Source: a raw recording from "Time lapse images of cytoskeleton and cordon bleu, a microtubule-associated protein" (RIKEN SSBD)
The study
The authors ask how microtubules affect condensate formation and actin assembly by the actin nucleator Cobl (cordon-bleu) at epithelial junctions, using live-cell imaging and assays with purified proteins.

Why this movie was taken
It is a photobleaching (FRAP) experiment on Cobl clusters at the cell-cell junction of a live Eph4 mouse mammary epithelial cell transiently expressing EGFP-tagged full-length mouse Cobl; a companion recording targets the apical membrane. Grey is EGFP-Cobl, the only channel; no junction, actin or microtubule marker is shown. Laser-scanning confocal, 100 frames set 5 s apart, 0 to about 515 s. The first 2 frames are pre-bleach; between frames 2 and 3 a 3 µm square (about 147 pixels wide), centred about 64% across and 42% down, was bleached at 488 nm. The bleach step probably added about 20 s (inferred; no per-frame times). The field is 11.4 x 8.4 µm, enlarged 5x to 0.0203 µm per pixel (acquired at 0.101), so fine detail is limited. Contrast is fixed and linear; there is no drift correction, so structures may move relative to the bleached square. No clock or scale bar is printed.

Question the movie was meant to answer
How does EGFP-Cobl fluorescence in the bleached junctional region change over time after bleaching, compared with unbleached regions?

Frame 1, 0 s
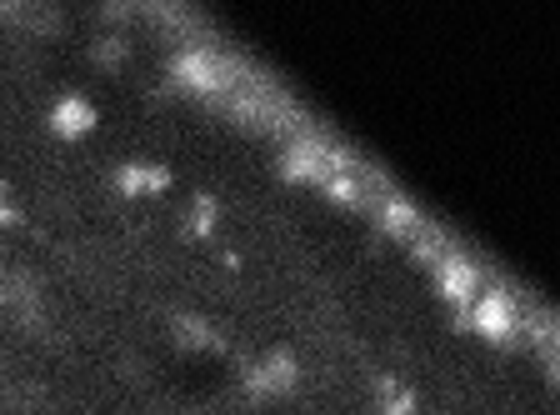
Cobl, an actin nucleator whose WH2 domains bind actin monomers and help start new filaments, is concentrated here along the border of an Eph4 mammary epithelial cell. In gut epithelium, Cobl helps build the fine actin filaments of the apical terminal web [PMC7341751]; in other cells syndapin I can tether it to membrane [PMC4559358]. This cell shows EGFP-Cobl as a continuous cortical band carrying brighter clusters roughly half a micrometre to one micrometre across, while the cytoplasm holds a dimmer diffuse pool and scattered bright puncta. The region beyond the border is dark, probably because the neighbour did not take up the plasmid, so the junctional signal likely comes from one cell only.

Clusters like these could be condensates that constantly swap molecules with the cytoplasm, or more stable assemblies held by actin, membrane partners or microtubules; their appearance alone cannot decide. Bleaching will test this: Cobl in the square, which covers a mid-stretch of the band with three clusters, will lose fluorescence, and any return must come from unbleached Cobl moving in. The two brightest clusters, farther along the same junction, lie outside and serve as a reference. For now the system is in its pre-bleach state, with Cobl unevenly distributed along the junction.

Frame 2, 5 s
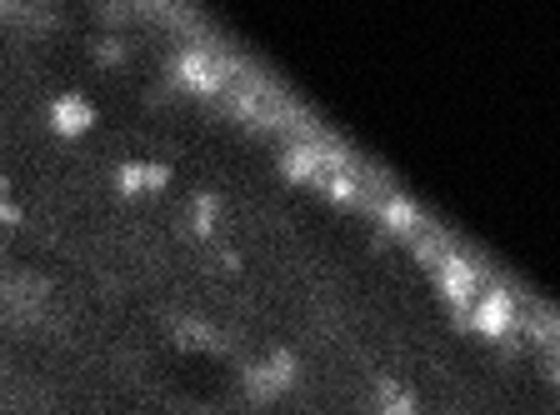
The junctional Cobl clusters hold their places and brightness over these 5 s, so before bleaching the system is steady at this timescale. The three clusters in the target stretch and the two bright reference clusters show no fusion, splitting or net movement along the border, which suggests that something at the cortex anchors them or that they are too large to wander far in 5 s. A steady outline says nothing about turnover, though: a cluster losing and gaining Cobl at equal rates would look the same as one whose molecules never leave.

The cytoplasmic assemblies also stay put, including the two-lobed one. Only the smallest punctum looks fainter and more diffuse; it may have moved slightly out of the focal plane, and one frame cannot show that it is dissolving. This stability gives a usable baseline, so a sudden loss confined to the square in the next frame can be attributed to the bleach.

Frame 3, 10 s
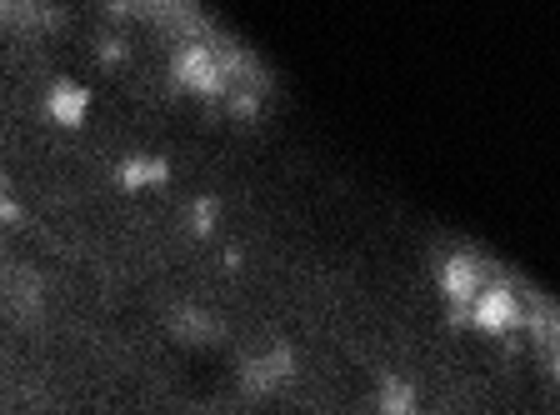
The laser has silenced the EGFP on Cobl along the mid-stretch of the junction. The protein is probably still in place, since bleaching destroys fluorescence without dismantling clusters. The cortical band and all three clusters there have fallen to about a tenth of their pre-bleach signal, so exchange during the bleach step was too slow to offset the loss. The bright reference clusters keep 80–90% of theirs and most cytoplasmic puncta remain bright, which ties the loss to the bleach.

The dark stretch runs about 5 µm along the border. The junction crosses the square obliquely, so some 4 µm of it lies inside; the rest, tapering at both ends, could come from light spreading beyond the square or from mobile Cobl passing through it during the roughly 20 s bleach. The adjacent cytoplasm has dropped to about half to three quarters of its signal, so the diffuse pool nearby has also lost fluorescence.

The smallest cytoplasmic punctum is distinct again, which fits a focus change better than dissolution.

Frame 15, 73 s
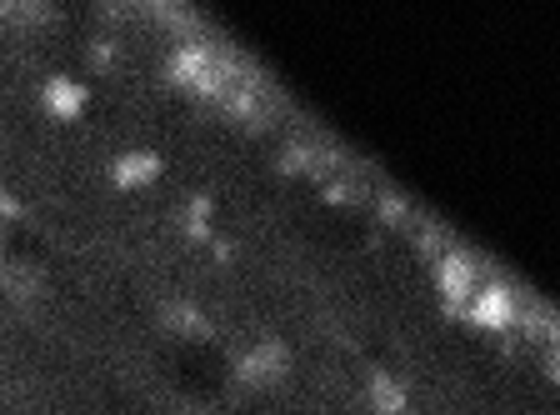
Unbleached Cobl is moving into the silenced stretch and gathering again at discrete cortical sites, so much of the junctional Cobl is exchangeable within tens of seconds. The cortical band is already faintly visible along its whole length by 21 s, at about 30% of its pre-bleach signal. Small clusters emerge from it around 31 s, reach about half their pre-bleach signal near 50 s, then brighten more slowly. Each reappears within about 0.2 µm of its old place, which suggests that binding sites or a condensate scaffold survived the bleach and are taking up fresh molecules.

The nearby cytoplasm regains signal first, reaching about 65–75% by 21 s, so diffusing Cobl probably supplies the cortex. The ends of the stretch look brighter, but they were less fully bleached; the gain over the first 15 s is nearly equal along the length. That fits local uptake from the cytoplasm better than sliding inward along the cortex, and no bright cluster travels in from outside. A small spot also appears beside the nearer reference, where the bleach had tapered off. Recovery is still under way at about 55%, so this does not yet define an immobile fraction.

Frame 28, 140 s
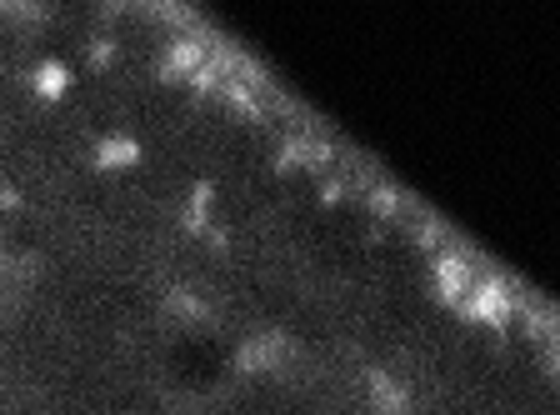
Cobl's return to the bleached junction is slowing. The band and two of the refilled clusters rise from about 55% to about two thirds of their pre-bleach signal between 73 and 140 s, while the middle cluster gains less. The rapid early refilling was therefore probably a readily exchanging pool, leaving Cobl that turns over over minutes or is retained. The nearby cytoplasm is back above 90% of its pre-bleach signal, so depletion of fluorescent supply can explain only a small part of the shortfall.

The sites persist without fusing, but they are not rigidly fixed. The cluster nearest the references creeps about 0.15 µm away from them, toward its neighbours, so whatever holds it can move or stretch along the border.

In the cytoplasm, the two brightest assemblies creep parallel to the junction in that same direction, by about 0.3 µm relative to the references, while their dimmer neighbours move less. That is far slower than typical motor-driven runs on microtubules, and fits a shared cytoskeletal network or local flow. One of them, two-lobed at the start, is becoming less elongated. Neither delivers Cobl to the bleached stretch, which favours resupply from the diffuse pool.

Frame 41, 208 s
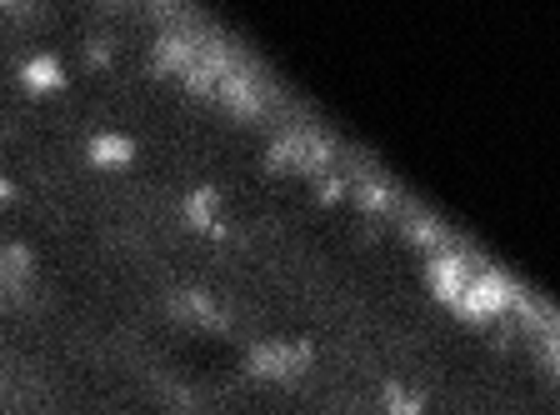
Cobl exchange at the bleached junction is now close to a plateau on this timescale. The bleached band gains only from about 68% to 71% of its pre-bleach signal between 140 and 208 s, and the middle cluster stays near 60%. With the nearby cytoplasm almost fully recovered, this strengthens the case for a slowly exchanging Cobl fraction.

The sites keep their order but not their spacing. The cluster nearest the references slides a further 0.2 µm from them, closing on its middle neighbour from about 1.1 to 0.9 µm, so this part of the cortex is stretching on one side and shortening on the other. The two reference clusters draw closer, from about 0.9 to 0.8 µm between centres, yet a dim cleft still separates them.

Farther along, an unbleached cluster group loses its bright core and becomes diffuse. A nearby cytoplasmic punctum dims too, so a local focus change is more likely than dissolution.

In the cytoplasm, the two brightest assemblies still creep along with the sliding cluster, by about 0.1 µm relative to the references, and the two-lobed one has become a short oval. Deeper assemblies move the opposite way, by roughly 0.3 to 0.4 µm relative to the references. Such slow, opposing movement suggests a deforming cytoskeletal network or local flow, and it delivers no Cobl to the bleached stretch.

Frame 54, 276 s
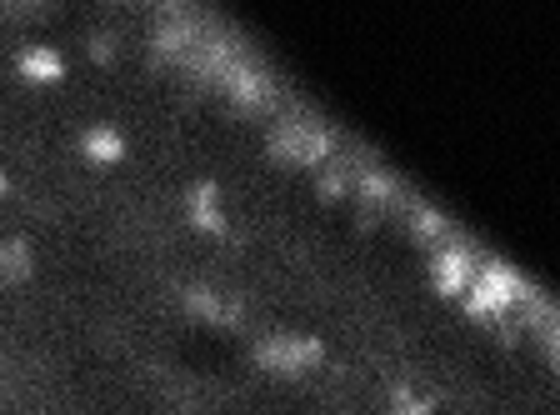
A two-lobed Cobl assembly in the cytoplasm has drawn together into a single nearly round body. Its length-to-width ratio falls from about 1.3 at 208 s to 1.15 at 276 s, completing a gradual rounding from about 2 at the start, while it grows no dimmer. That is what slow coalescence of viscous, liquid-like material would look like, although turning end-on to the view could mimic it.

The junctional reference clusters do the opposite: they move apart again, from about 0.8 to 0.9 µm between centres, and the cleft between them deepens by 239 s. They were probably only apposed, or are held by a cortical scaffold that resists merging.

Cobl in the bleached stretch shows no clear further gain, at about 72% of its pre-bleach signal, so the near-plateau holds for another minute. Its clusters keep their order, while the one nearest the references slides about 0.1 µm farther from them. The border as a whole shifts outward by about 0.15 µm.

The elongated assembly nearer the bleached stretch looks like one body. The opposing drift of bright and deeper assemblies continues more weakly, at about 0.1 to 0.2 µm along the junction.

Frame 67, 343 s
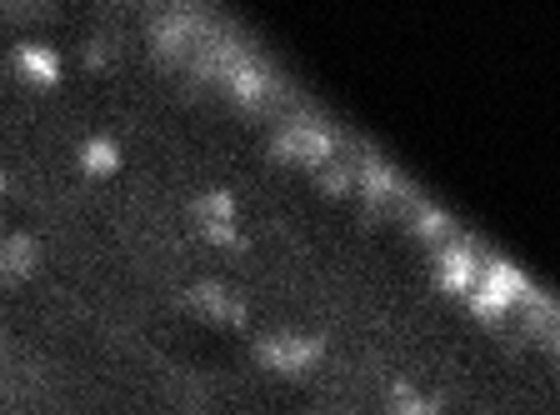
Cobl at the bleached junction stays on its near-plateau: the band sits at about three quarters of its pre-bleach signal and shows little further gain, while the middle cluster remains near 55%. Since the nearby cytoplasm is essentially refilled, the Cobl still missing is probably replaced too slowly to detect over another minute, though focus also affects single clusters.

The sliding along the border comes to rest near 300 s. By then the cluster nearest the references has moved about 0.6 µm from the nearer one since the start, and the bleached clusters now hold their spacing. The reference clusters remain separated by their cleft, so close neighbours at the cortex still do not merge.

In the cytoplasm, the elongated assembly nearer the bleached stretch shows two lobes again from about 312 s and looks broader and dimmer by 343 s. Its earlier single-body appearance was therefore probably reorientation or incomplete contact; a focus change could explain the dimming. It has shifted roughly 0.3 µm, mostly parallel to the junction, while the assembly that rounded up stays round and creeps about 0.3 µm deeper relative to the border. Such slow, differing paths fit a locally deforming cytoskeletal network better than one uniform flow, and neither assembly approaches the bleached stretch.

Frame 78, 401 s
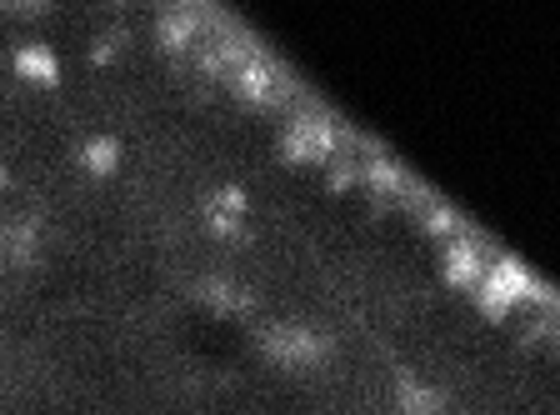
Cobl at the bleached junction remains on its near-plateau. The refilled clusters keep their order and spacing and change little through 390 s. The cortex looks crisper and brighter at 401 s, but so does the whole cell edge, including unbleached stretches, while deeper cytoplasmic assemblies blur. A shift in the focal plane explains this better than a late burst of Cobl exchange.

The unbleached cluster group that became diffuse around 208 s shows distinct bright spots again at 401 s. That supports the earlier reading that it had left focus rather than dissolved, although local reassembly is not excluded. The reference clusters still keep their cleft, so these cortical neighbours have stayed distinct for the whole recording so far.

In the cytoplasm, the multi-lobed assembly nearer the bleached stretch shows several bright subregions, suggesting internal rearrangement or a different optical section, while the one that rounded up stays round. The multi-lobed assembly and the two nearby deeper ones now shift roughly with the junction, so the opposing drift has largely subsided, and none delivers Cobl to the bleached stretch.

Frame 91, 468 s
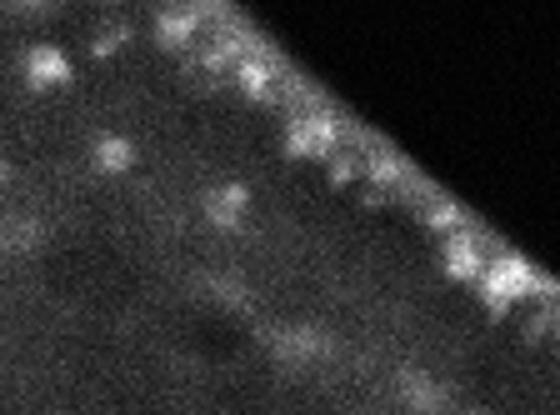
Cobl at the bleached junction stays on its near-plateau. The refilled clusters keep their order and spacing, and the bleached band stays near 87% of its pre-bleach signal, a level that includes the sharper focus since about 400 s. The largest cluster brightens a little more and now matches its pre-bleach level, whereas the middle one stays near 60%. Sites therefore differ in how much of their Cobl has been replaced, unless focus flatters one and not the other. The reference pair keeps its cleft.

In the cytoplasm, the large bright assembly and the round one farthest from the bleached stretch now creep together, mostly parallel to the junction, by about 0.2 µm relative to it and opposite to their early drift. The pace is roughly 4 nm/s after 421 s, far slower than typical motor runs. Shared motion over this distance fits a deforming network or local flow that carries them, so the lull at 401 s was temporary. The multi-lobed assembly nearer the junction instead moves with the border.

The deeper assemblies dim gradually while the cortical clusters stay sharp, so they are probably leaving focus, though slow Cobl loss is possible.

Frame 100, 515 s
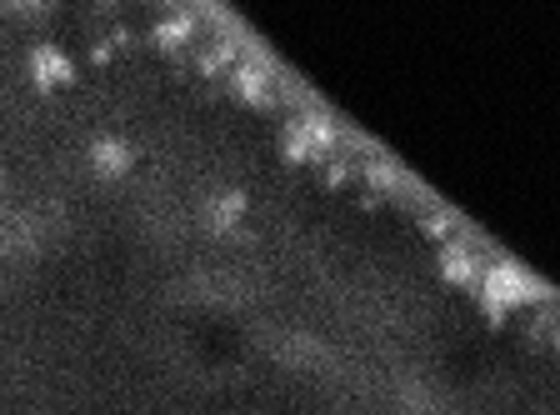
Cobl at the bleached junction ends the recording on its near-plateau. The refilled clusters keep their order and spacing and show no gain beyond flicker. Against its own pre-bleach signal, the largest is back to about 100%, the one nearest the references to about 80%, and the middle one to only about 60%. Both reference clusters dim by about a tenth, as does the small spot beside them that refilled in the bleached margin, so the narrowing gap between the largest refilled cluster and the nearer reference reflects the references, through focus, imaging bleaching or slow Cobl loss, not new recovery.

The reference cleft persists. Cytoplasmic assemblies mostly shift with the junction, and the deepest fade further, probably out of focus. One small elongated assembly resolves into two spots, by separation or sharper focus.

Overall, Cobl exchanges within tens of seconds at persistent cortical sites, then changes little for minutes, while the sites themselves slid slowly along the border during the first five minutes. This fits dynamic molecules on a tethered but deformable scaffold; without a microtubule or actin marker, the anchor remains unknown.

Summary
Cobl, an actin nucleator, forms a cortical band with brighter clusters at this Eph4 cell border, and its molecules exchange faster than the clusters rearrange. Before bleaching (0–5 s) the clusters are steady. At 10 s the laser has silenced EGFP-Cobl along about 5 µm of the border, including three clusters. The band is faintly visible again by 21 s. Clusters re-emerge around 31 s, reach about half their pre-bleach signal near 50 s, then gain slowly to a near-plateau by about 140–208 s.

They refill in their original order, almost equally along the stretch, after the nearby cytoplasm has begun to recover, and no bright cluster travels in. The source is therefore probably diffusing cytoplasmic Cobl. The sites survive the bleach but are not fixed: the cluster nearest the references slides about 0.6 µm away from the nearer one by 300 s, then stops. The two brightest unbleached neighbours approach to about 0.8 µm at 208 s and part without merging, whereas a two-lobed cytoplasmic assembly slowly becomes round. Cytoplasmic assemblies creep slowly and never supply the bleached stretch. After about 400 s, focus changes sharpen the cortex and blur deeper assemblies.

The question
EGFP-Cobl in the bleached stretch drops to about 11% of its pre-bleach signal, recovers to about 57% by 73 s and 71% by 208 s, and reaches only about 75% by 343 s. The rise is roughly exponential, with a half-time near 30 s. The unbleached reference clusters stay between about 80 and 100%.

Recovery is unequal. Before the late focus shift, the three clusters stand at about 84, 54 and 76% of their own pre-bleach levels; at the end, at about 100, 62 and 79%. The nearby cytoplasm is back above 90% by 140 s, so a depleted supply explains little of the shortfall. Part of the Cobl, most clearly at the middle cluster, probably exchanges over many minutes, but an immobile fraction is uncertain because focus alone made an unbleached cluster group drop to about 60%. The effect of microtubules is not tested.

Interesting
1. A cytoplasmic Cobl assembly rounds up: its two lobes become one body, with length-to-width falling from about 2 to 1.1 over some 300 s. The junctional reference pair, equally close, never merges. Cobl assemblies may be viscous liquids that the cortex tethers apart. Confidence is high in the shape change, moderate in coalescence, since an end-on turn could mimic it. Volume imaging, and half-cluster bleaching with actin or microtubules depolymerised, would test it.

2. Clusters sit on the cytoplasmic side of a smoother Cobl rim, most clearly at 515 s. Membrane-associated Cobl and cluster Cobl could be two pools. Confidence is low to moderate, because a sloping membrane would look similar. Three-dimensional imaging with membrane and actin markers, plus separate FRAP of rim and clusters, would distinguish these.

3. The border deforms along its length. Until about 300 s a bleached cluster slides from the references at about 2 nm/s, and the two brightest cytoplasmic assemblies creep the same way by about 1 µm; deeper ones reverse after 140 s, and the bright ones turn back at about 4 nm/s after 421 s. A deforming cortical network may carry them. Confidence in the motion is moderate to high; in its cause, low. Tracking with microtubule and actin markers, then nocodazole or myosin inhibition, would test it.

